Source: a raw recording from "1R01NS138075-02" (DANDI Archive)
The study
The authors image neurons of the anterior cingulate cortex (ACC) in mice and record behaviour in sessions with a mirror, to study which circuits underlie mirror-induced self-directed behaviour.

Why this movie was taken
It is one of many recordings collected to relate ACC activity to behaviour around a mirror; this excerpt was not chosen for what it shows and may be uneventful. An adult male C57BL/6J mouse moves freely in an open box with a mirror on one wall. ACC neurons express GCaMP6f (brighter when calcium rises), imaged with a head-mounted one-photon miniscope. Left: fluorescence at fixed contrast. Right: the same field, each pixel minus its 25th percentile in this clip, so steady brightness is removed. The clip begins 30.2 min into a 45 min recording and lasts 59.65 s: 200 frames, about 0.3 s apart, each averaging 6 raw frames taken at about 20 per second, so faster changes are blurred. The stored movie appears downsampled and background-filtered; dark halos around bright cells are likely artefacts. No motion or bleaching correction was added. Scale and orientation are uncertain. Mirror approaches are not marked and no behaviour video is shown.

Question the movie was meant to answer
How does the activity of ACC neurons vary over time while a mouse is free to approach a mirror?

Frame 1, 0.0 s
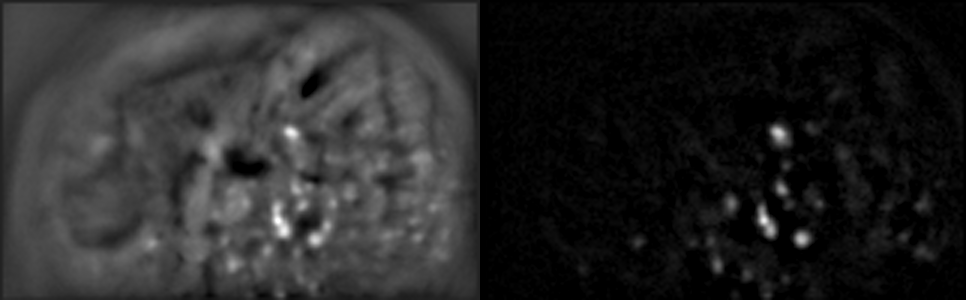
The anterior cingulate cortex is a medial frontal area whose neurons, in other studies, carry signals about attention, action outcome, pain and the state of self and others. Excitatory pyramidal cells drive one another and distant targets, while local inhibitory cells usually keep firing sparse; this movie does not separate the two types. When a neuron fires a burst, calcium enters through voltage-gated channels and binds GCaMP6f, which brightens within tens to hundreds of milliseconds and dims more slowly as calcium is pumped out and leaves the sensor. The experiment asks how this activity varies while the mouse is free to approach a mirror.

At this moment a small subset of the population is active. About half a dozen compact, soma-sized spots stand clearly above their own low level for the clip, including two touching spots, probably neighbouring cells, a round cell near them and a more isolated cell beyond the cluster. Several others are weakly raised, and most of the field is quiet. Many cells visible in the raw view nearly vanish after subtraction, so their light is mostly steady. The dark, elongated gaps are probably blood vessels. These calcium rises began before the clip, so their onset and any link to the mirror are unknown.

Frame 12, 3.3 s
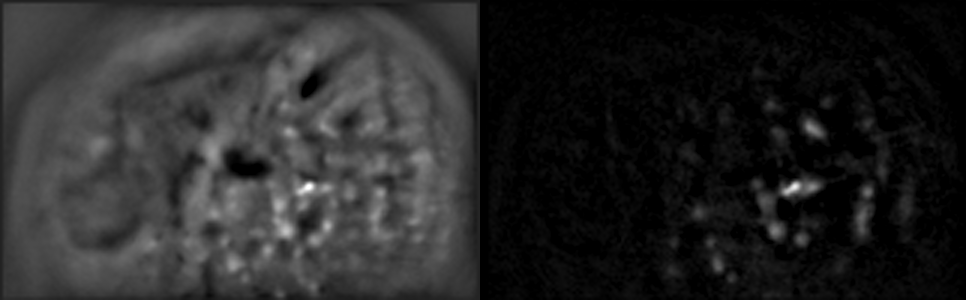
The active set of ACC neurons turns over within about three seconds: cells active at the start fall quiet as others take over. The isolated cell and the touching pair fade, halving in about 1.5 s, and the round cell fades more slowly. A half-decay near 0.4 s has been reported for GCaMP6f in a fly synapse preparation, but high indicator expression can slow the decay (PMC4846379), so tapering firing is only one explanation. The outer member of the pair brightens again briefly at 2.7 s, which does point to new spikes.

New calcium rises start at different times. A cell on the near side of the cluster brightens sharply from 0.3 s, peaks near 0.9 s and then declines. Of two adjoining cells farther out, one rises from about 0.6 s and peaks near 1.5 s; the other follows, peaking near 2.1 s. Another beyond the cluster builds from 1.8 s. By 2.7 s an elongated, two-part source appears and becomes the brightest by 3.3 s, probably two neighbouring somata. A slight tissue shift may add to its shape, since faint streaks appear too, but the other cells hold their positions.

These staggered onsets argue against one synchronous population burst. Their relation to the mirror remains unknown.

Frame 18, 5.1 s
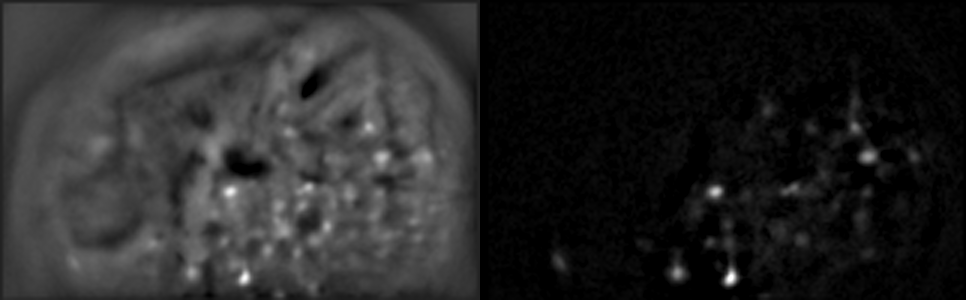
ACC activity passes to another, largely different set of neurons, again through staggered onsets. The elongated source holds until about 3.6 s and then declines over the next 1.5 s, as do the cells around it. Its outer part started to rise earlier and also fades slightly sooner than its inner part, which modestly supports two separate somata with their own firing.

As these cells decline, a neuron at the near edge of the field, weakly active around 1.8 s, returns by 3.9 s and climbs strongly to 5.1 s, so it probably keeps firing. A smaller cell just inside it rises alongside but peaks near 4.2 s and is fading by 5.1 s. A neighbour along the edge climbs from about 4.2 s. Around 4.8 s, a cell beside the large dark gap and a few on the opposite side of the field begin to rise, and they are clearly brighter at 5.1 s. Near-coincident onsets in such distant cells could reflect shared input, but one instance may be chance. The tissue is nearly still at 4.8–5.1 s, so the straight streak attached to a rising cell on the far side is unlikely to come from movement; it could be a dendrite, although filtering could also draw it out.

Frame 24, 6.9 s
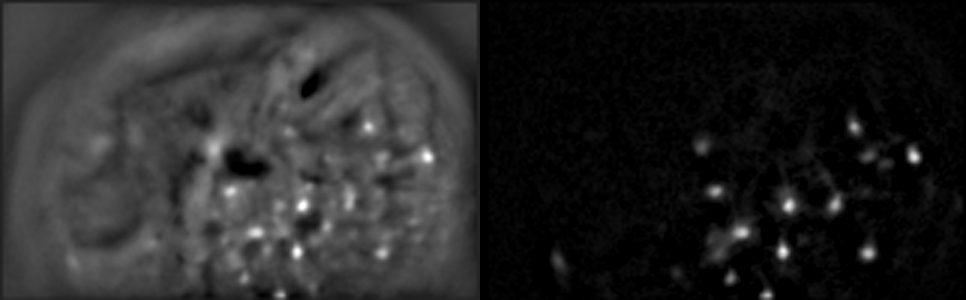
The active ACC population turns over again, but this time more cells join than leave, and several begin nearly together. The near-edge neuron, which seemed to be in sustained firing, declines from about 5.4 s, as does its neighbour along the edge. The cell beside the large dark gap peaks near 5.7 s and then fades.

Meanwhile, four neurons spread through the cluster emerge between about 5.4 and 5.7 s and climb for roughly a second, while a cell on the far side also strengthens to 6.9 s. GCaMP6f responds faster than this, so these climbs probably reflect continued firing that builds up calcium. The grouped onsets would fit shared input or mutual excitation, but four cells starting within a few frames could also be chance.

Recruitment continues: by 6.3 s another cell lights up across the gap, and a neuron inside the near edge brightens sharply through 6.9 s. The diffuse glow beside that neuron could be out-of-focus cells or active neuropil.

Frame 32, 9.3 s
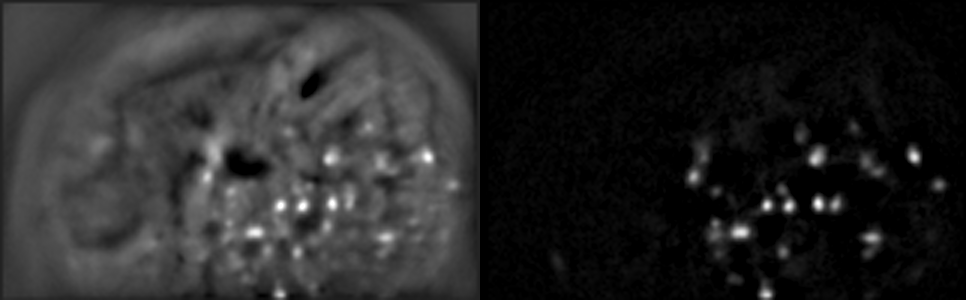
ACC activity reaches a broad phase: new neurons join while several of the earlier ones stay active. The central neuron, the far-side cell and the cell inside the near edge remain bright for the whole 2.4 s. The near-edge cell shows the clearest continued firing, because it peaks near 7.5 s, dips by 8.4–8.7 s and brightens again. The far-side cell keeps three quarters of its peak more than a second later, which also suggests ongoing spikes. The central neuron's fall after 7.8 s could be calcium clearance alone. Recurrent excitation or lasting input could support this activity.

Recruitment is still staggered. By 7.8 s a neuron emerges between the central cell and its bright neighbour, and it strengthens through 8.4 s. A cell on the central neuron's other flank builds slowly until 9.3 s. This order does not suggest a wave sweeping across the tissue, and the differing time courses indicate separate cells rather than spilled light. Cells beside the gap and at the far edge also rise by 7.8 s, and another beyond the row brightens sharply from 9.0 s.

Other neurons fade gradually, including one on the near side of the row. The diffuse glow partly resolves into compact spots, which favours several cell bodies over neuropil alone.

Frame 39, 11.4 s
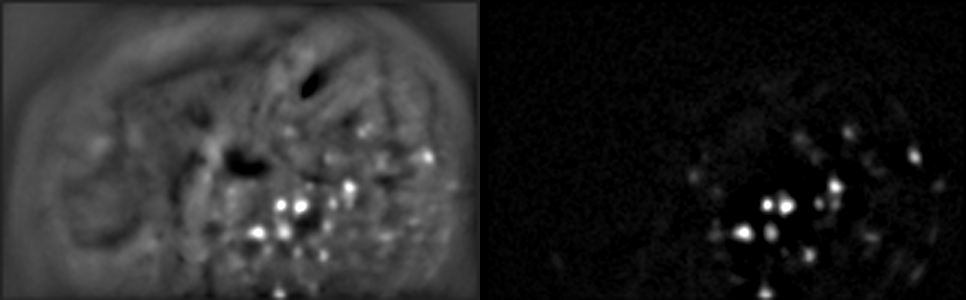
ACC activity narrows to fewer, stronger neurons: most of the spread-out cells wind down while a few in the middle of the cluster intensify. The cells beside the large dark gap and the bright cell beyond the central row fade gradually, and the outer pair in that row dims with them. In contrast, one neuron of the inner pair and the cell on the near side of it brighten from about 9.9 s to 10.8 s and stay high, so their firing has probably increased again. Local inhibition could help silence the others, but lost input would look the same.

Recruitment remains staggered. A cell on the near side appears by 9.9 s and climbs until about 11.1 s. By 10.8 s another emerges next to the intensifying cells and is still rising at 11.4 s. A third, next to the fading outer pair, sharpens from a faint elongated glow into a bright soma between 10.8 and 11.4 s. A cell farther out is bright at 10.8 s but already weaker by 11.4 s, a briefer response. Mixed persistence and turnover argue against a uniform drop in excitability.

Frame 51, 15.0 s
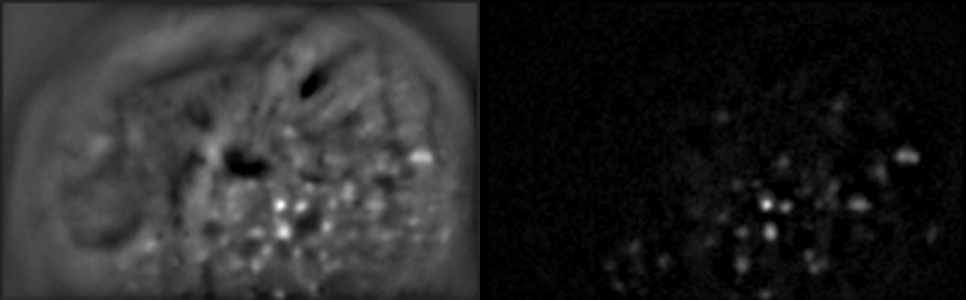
The strong central ensemble winds down, and ACC activity becomes weaker and more widely scattered. Its members do not stop together: one neuron of the inner pair and the outlying cell on the near side fade steadily from 11.4 s, and the cell beside the outer pair follows from about 12.0 s. Meanwhile, the other inner-pair neuron stays bright, and the cell next to it, still rising at 11.4 s, strengthens until about 13.2 s before declining. These opposite changes among close neighbours argue against a focus shift or common silencing. Most of these cells halve within about 1–2 s, so firing may simply stop and leave calcium to clear; the inner-pair neuron, slower at about 2.4 s from its peak, may taper.

At 13.2 s a source briefly lights up against the persistent inner neuron, probably an adjoining cell. The far-side source broadens between about 12.6 and 13.8 s, most likely because a neighbouring cell joins it, although local tissue movement is possible. By 15.0 s an elongated source appears beyond the outer pair, and several weak cells rise along the near edge, so recruitment continues but at lower amplitude.

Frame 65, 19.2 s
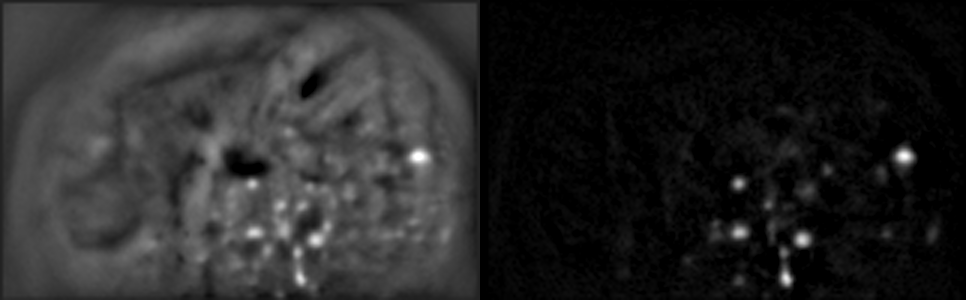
ACC activity concentrates again in a few strong neurons, largely different from the central ensemble, which keeps fading. By 15.6 s a neuron beside the large dark gap rises together with a two-part source farther out. The gap-side cell peaks near 16.5 s, dims until 18.0 s, then brightens again sharply by 18.6 s, which probably reflects two bouts of firing. The far-side source changes from broad and dim to compact and bright between 16.5 and 17.7 s and stays high, so one of its suspected cells probably now dominates.

Recruitment stays staggered on the near side. One cell peaks around 17.7 s and fades; another, nearly quiet at 17.1 s, is bright by 17.7 s and holds; a third climbs from 17.7 s to 19.2 s; and a source nearer the edge appears by 18.6 s. Faint tissue outlines appear by 19.2 s, so slight movement may stretch some sources, but it cannot explain these separate time courses.

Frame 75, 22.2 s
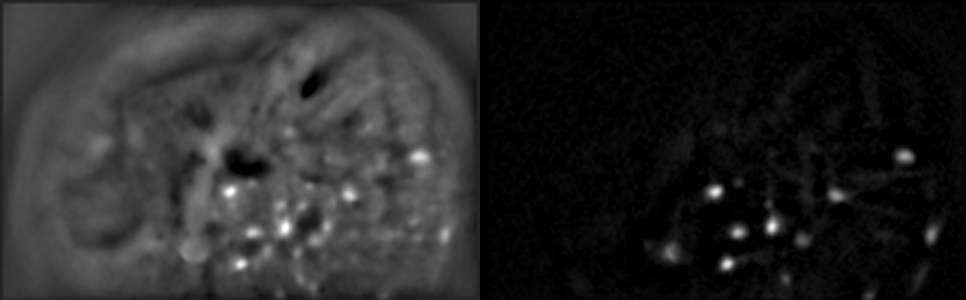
ACC activity passes to another set of neurons, and two cells beside the large dark gap show the handover most clearly. The gap-side neuron fades steadily from 19.2 s, while a close neighbour emerges by 21.3 s and is bright by 22.2 s. Both are visible together at 21.6 s, so these are separate neurons rather than one shifted cell.

Two cells across the gap appear nearly together at 20.1 s and are fading by 21.3 s, probably after brief bursts, perhaps driven by shared input. In contrast, a central neuron builds from 19.8 s and stays high through 22.2 s, consistent with continued firing, while its neighbour brightens until about 21.3 s and then declines. The far-side source holds until 20.7 s before fading, and another near-side cell climbs sharply after 21.3 s.

A broad patch near the cluster's border grows from 20.7 s; it could be out-of-focus cells or neuropil. Streaks flash up at 22.2 s, but the tissue as a whole is displaced no more than usual, and movement could not produce the opposite changes among neighbours.

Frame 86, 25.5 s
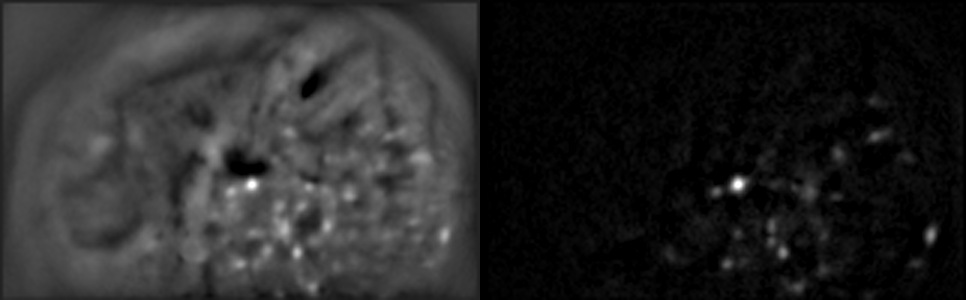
The ensemble of 22.2 s winds down largely in parallel, leaving ACC activity weak and scattered until one neuron beside the large dark gap fires strongly. Several central and near-side cells, the outlying far-side cell and the current gap-side cell all fade, mostly halving within about 2 s. Firing may stop in all of them as shared drive falls or inhibition grows, with calcium clearance setting the slow fade. The cell near the outer edge brightens to about 24.0 s, which argues against a global drop in signal.

The gap-side handover now reverses. The neighbour that was almost dark at 22.2 s stays dark until about 24.3 s, then climbs to become the brightest cell by 25.5 s. Its position suggests it is the neuron that faded after 19.2 s, now in another bout. A faint spot between the two gap-side cells brightens briefly near 23.4 s, probably a third source.

Smaller responses remain staggered: a cell across the gap peaks near 23.7 s and fades, while a small near-side cell rises at 22.8 s, dims, and brightens again at 25.5 s. These repeats suggest that individual neurons can rejoin the active set within seconds.

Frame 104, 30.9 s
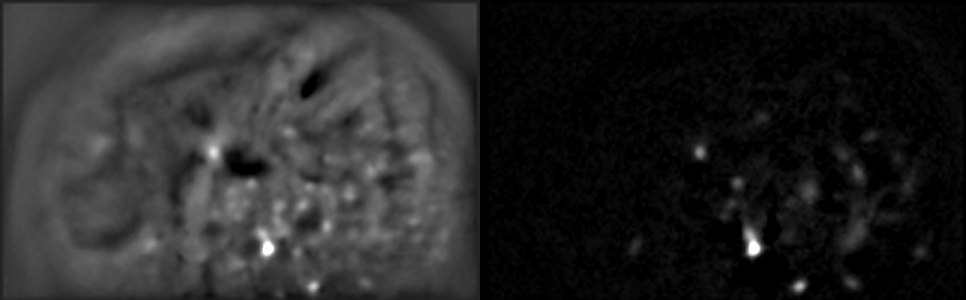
ACC activity passes from the neuron beside the large dark gap to a few strong neurons elsewhere, through overlapping rises and declines. The gap-side neuron peaks near 26.4 s and then fades over more than four seconds. This is much slower than GCaMP6f clearance alone, so its firing probably tapers. The long-lasting outer-edge cell also quiets, and is nearly dark by 29.1 s.

A near-edge neuron strengthens by 27.3 s and stays raised to 30.9 s, probably through continued firing. A near-side neuron sharpens from a faint, elongated glow at 28.2 s into a compact soma by 29.1 s, then climbs to become the brightest cell. Its extension at 30.9 s could be an adjoining cell or a process; tissue movement is less likely, since nearby cells stay in place.

At the opposite end of the gap, another source returns after a weak rise at 26.4–27.3 s, peaks near 30.0 s and starts to dim. Several other cells respond around 29.1 s and weaken within a second, so brief and sustained activity coexist.

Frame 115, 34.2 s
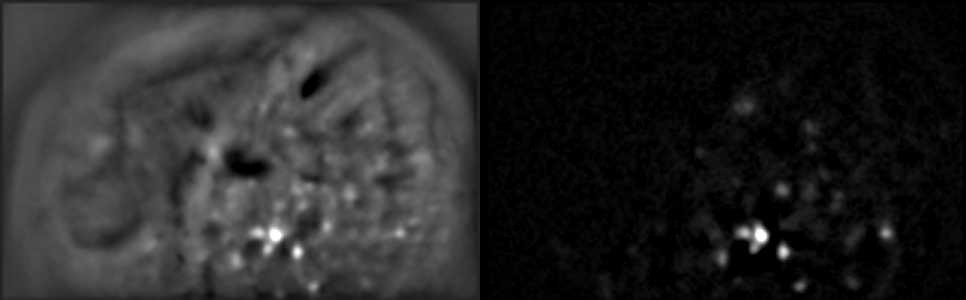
Activity passes between touching ACC neurons on the near side of the cluster. The extension seen at 30.9 s resolves into a second compact source by 31.5 s, which favours an adjoining soma over a process. The first cell dims from about 31.2 s and the second from 32.1 s, while a third emerges against them at 33.0 s and becomes the brightest by 34.2 s, as the first fades to a small remnant. The second brightens again from 33.9 s, probably in a new bout. Since all three are visible together at 33.6 s, this is a handover rather than one cell shifting. Mutual excitation could link such close neighbours, but shared input with different firing times would look similar.

Two cells flanking this group also appear nearly together at 33.0 s, then diverge: one weakens after 33.6 s while the other keeps brightening. This fits a common trigger followed by separate firing, though one coincidence is weak evidence. Farther out, a cell rises from about 33.0 s. Meanwhile, the source at the end of the gap fades almost completely and the near-edge neuron continues its slow fall, so activity becomes concentrated locally.

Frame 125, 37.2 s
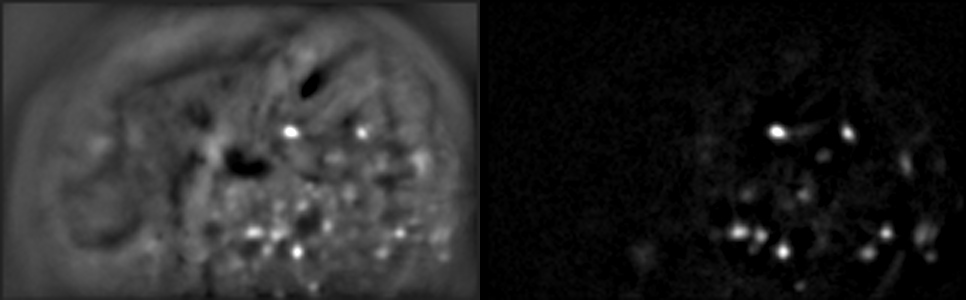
ACC activity spreads from the touching near-side group to neurons across the cluster, so the local concentration seen at 34.2 s was temporary. In that group, the brightest cell fades gradually, while its neighbour strengthens until about 35.7 s, dims by 36.6 s and then brightens again. By 37.2 s their ranking has reversed, another handover without a shift in position. The flanking cell dims until 36.6 s, then brightens sharply by 37.2 s. Its new bout coincides with the neighbour's return, so the two may share input, although one coincidence is weak evidence.

Farther out, one neuron appears by 35.1 s, peaks near 36.3 s, dims and is rising again at 37.2 s. A second, nearer the large dark gap, emerges by 36.0 s and becomes the brightest cell by 37.2 s. A round, weaker source between these two appears at 36.3 s and soon dims. Meanwhile, cells toward the outer edge rise from 35.7 s. Recruitment of distant cells over about two seconds does not look like local spread; it could reflect changed input or independent firing, and the cause is unseen. Streaks near the edge at 37.2 s come without measurable displacement of the tissue, so movement is unlikely to explain these compact, separately timed rises.

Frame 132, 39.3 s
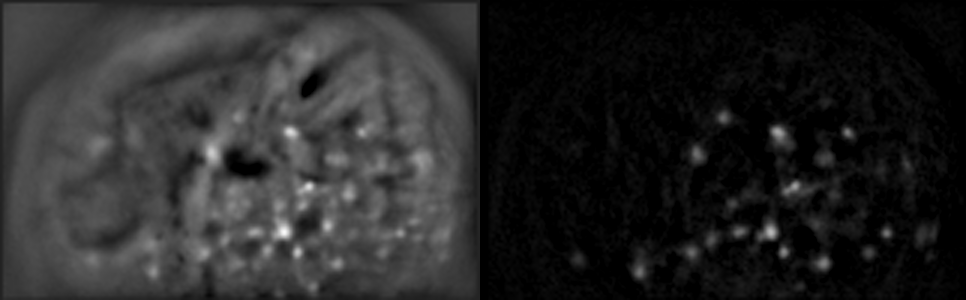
ACC activity changes from a few strong neurons to a larger, weaker and more widespread set. The two brightest cells farther out and the strong near-side cell fade gradually from about 37.5 s, halving in roughly 2 s, so their firing may end at about the same time, while recruitment moves to other parts of the population.

Within the cluster, a source appears against one near-side cell by 37.8 s and becomes the brighter of the two by 38.7 s. Both are visible together at 38.4 s, so this is another handover between touching neurons. A cell beside the large dark gap emerges by 38.4 s, and a second follows by 39.0 s. Beyond the cluster, a diffuse glow sharpens into a compact source, probably a soma, and a more distant cell joins it. A central, elongated source and another near-side cell rise last, after 38.7 s.

These staggered onsets in distant cells do not look like spread between neighbours; changing input or independent firing could produce them. Slight movement may contribute to the elongated source, but it cannot explain the other separately timed rises.

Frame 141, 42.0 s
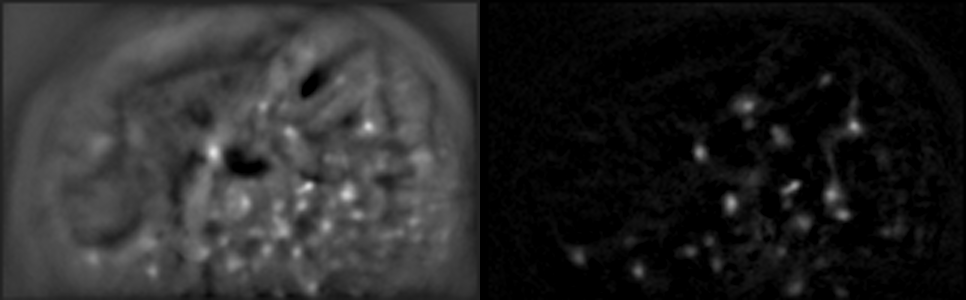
ACC activity briefly concentrates in the central elongated source, then passes to separate neurons around it. This source climbs to its brightest near 40.5 s, falls from 40.8 s and is below half by 42.0 s, an ordinary decay here. It lies where the elongated source stood at 3.3 s, so the same cells have probably fired again. It keeps its shape and position after the streak beside it vanishes, so movement now looks an unlikely cause; it is probably two touching somata firing together. The farther-out cell brightens again near 40.2 s and persists until 41.4 s, while the near-side cells of 39.3 s fade, so firing continues in some neurons as it ends in others.

Two close neighbours then hand over: one emerges by 40.5 s and peaks near 41.1 s, while the other appears at 41.1 s and is the brighter by 42.0 s. The gap-side cell almost fades by 41.1 s, then returns by 42.0 s, probably in a new bout, as cells across the gap and farther out also brighten. These near-coincident rises could reflect shared input. The thin line between two outer cells appears with tissue outlines, so it is weak evidence for a dendrite.

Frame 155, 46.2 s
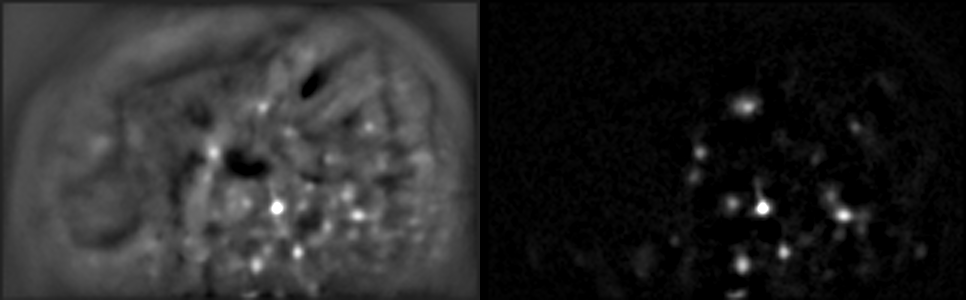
ACC activity passes from the scattered set of 42.0 s to one strongly firing neuron in the cluster, with a few others joining late. This neuron emerges by 44.1 s, is bright by 44.7 s, dips at 45.3 s and is brighter still at 46.2 s, so it probably fires in two bouts close together. A short, tapering extension stays attached as the soma brightens, while the tissue is still; it could be a dendrite, but a diffuse glow nearby at 43.5 s leaves an out-of-focus cell or neuropil possible. By contrast, the thin line between the two outer cells fades by about 43.5 s while both stay bright and the tissue settles, weakening the case for a dendrite there.

Other neurons peak in turn and fade: the outer cell near 42.9 s, the strong neuron's neighbour and a briefer cell near 43.8 s, and the gap-end cell near 44.4 s. By 46.2 s, a cell that had nearly faded by 45.3 s returns strongly in the same place, probably in a new bout, as two near-side cells and the source across the gap also brighten. Shared input could group these late rises.

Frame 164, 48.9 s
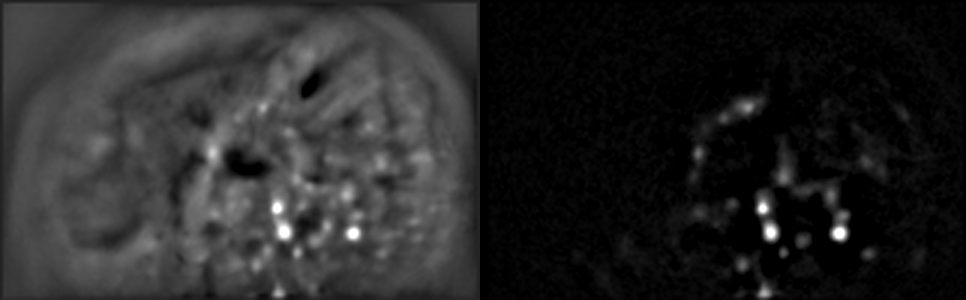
ACC activity passes between close neighbours at two places in the cluster, about a second apart. The returning cell of 46.2 s fades after 46.5 s while an adjoining neuron, first clear at 46.8 s, matches it by 47.4 s and dominates by 48.0 s. The strongly firing neuron then dims, and a neighbour emerges by 48.0 s and outshines it by 48.9 s. Both members of each pair stay visible in place, so these are separate cells. Local excitation or differently timed shared input could explain either handover.

The strong neuron's tapering extension shrinks as its soma dims, modestly favouring a dendrite, but the broader glow there at 48.9 s suggests another contribution.

The two near-side cells gradually quiet, whereas a near-edge cell brightens by 48.6 s. A tapered glow also grows from 48.0 s, perhaps an out-of-focus cell or neuropil. The arc beside the gap contains several separate spots, probably weakly active cells. It and the faint link between sources appear late, with little displacement of the tissue, so movement is unlikely to explain them; the link could be an active process or out-of-focus cells.

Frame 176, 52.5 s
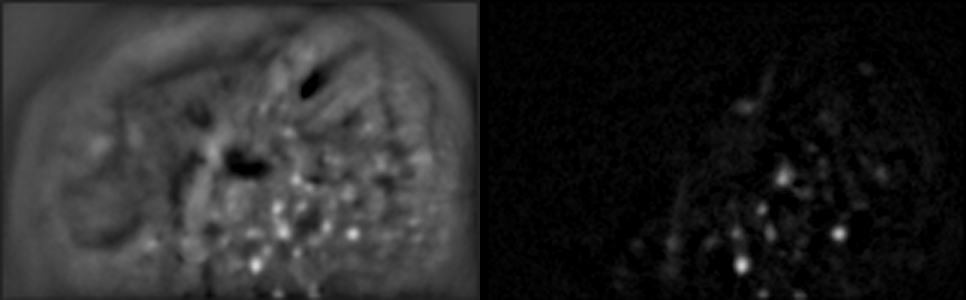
The neurons that dominated at 48.9 s wind down, leaving ACC activity weaker until one near-side cell fires strongly. The two close neighbours within the cluster halve in about 1.8 s, close to the usual pace of decay here, so they may simply have stopped firing. The bright cell across from them takes nearly 4 s, which suggests that its firing tapers as shared drive falls or inhibition grows. The near-edge cell strengthens until about 49.5 s before it dims. These different rates, and the rise of other cells meanwhile, argue against a global loss of signal.

An elongated, two-part source emerges at 49.5 s, peaks near 50.7 s and fades, probably two touching somata; an outlying cell follows a similar course. The tapered glow dims until about 50.1 s, then returns with a compact base by 51.9 s, which favours a soma, perhaps with a dendrite. The faint link's inner part persists as a curved body after its streaks vanish, so it probably includes a real active source. By 52.5 s, a near-side cell that was weak at 51.9 s brightens sharply as its neighbour dims.

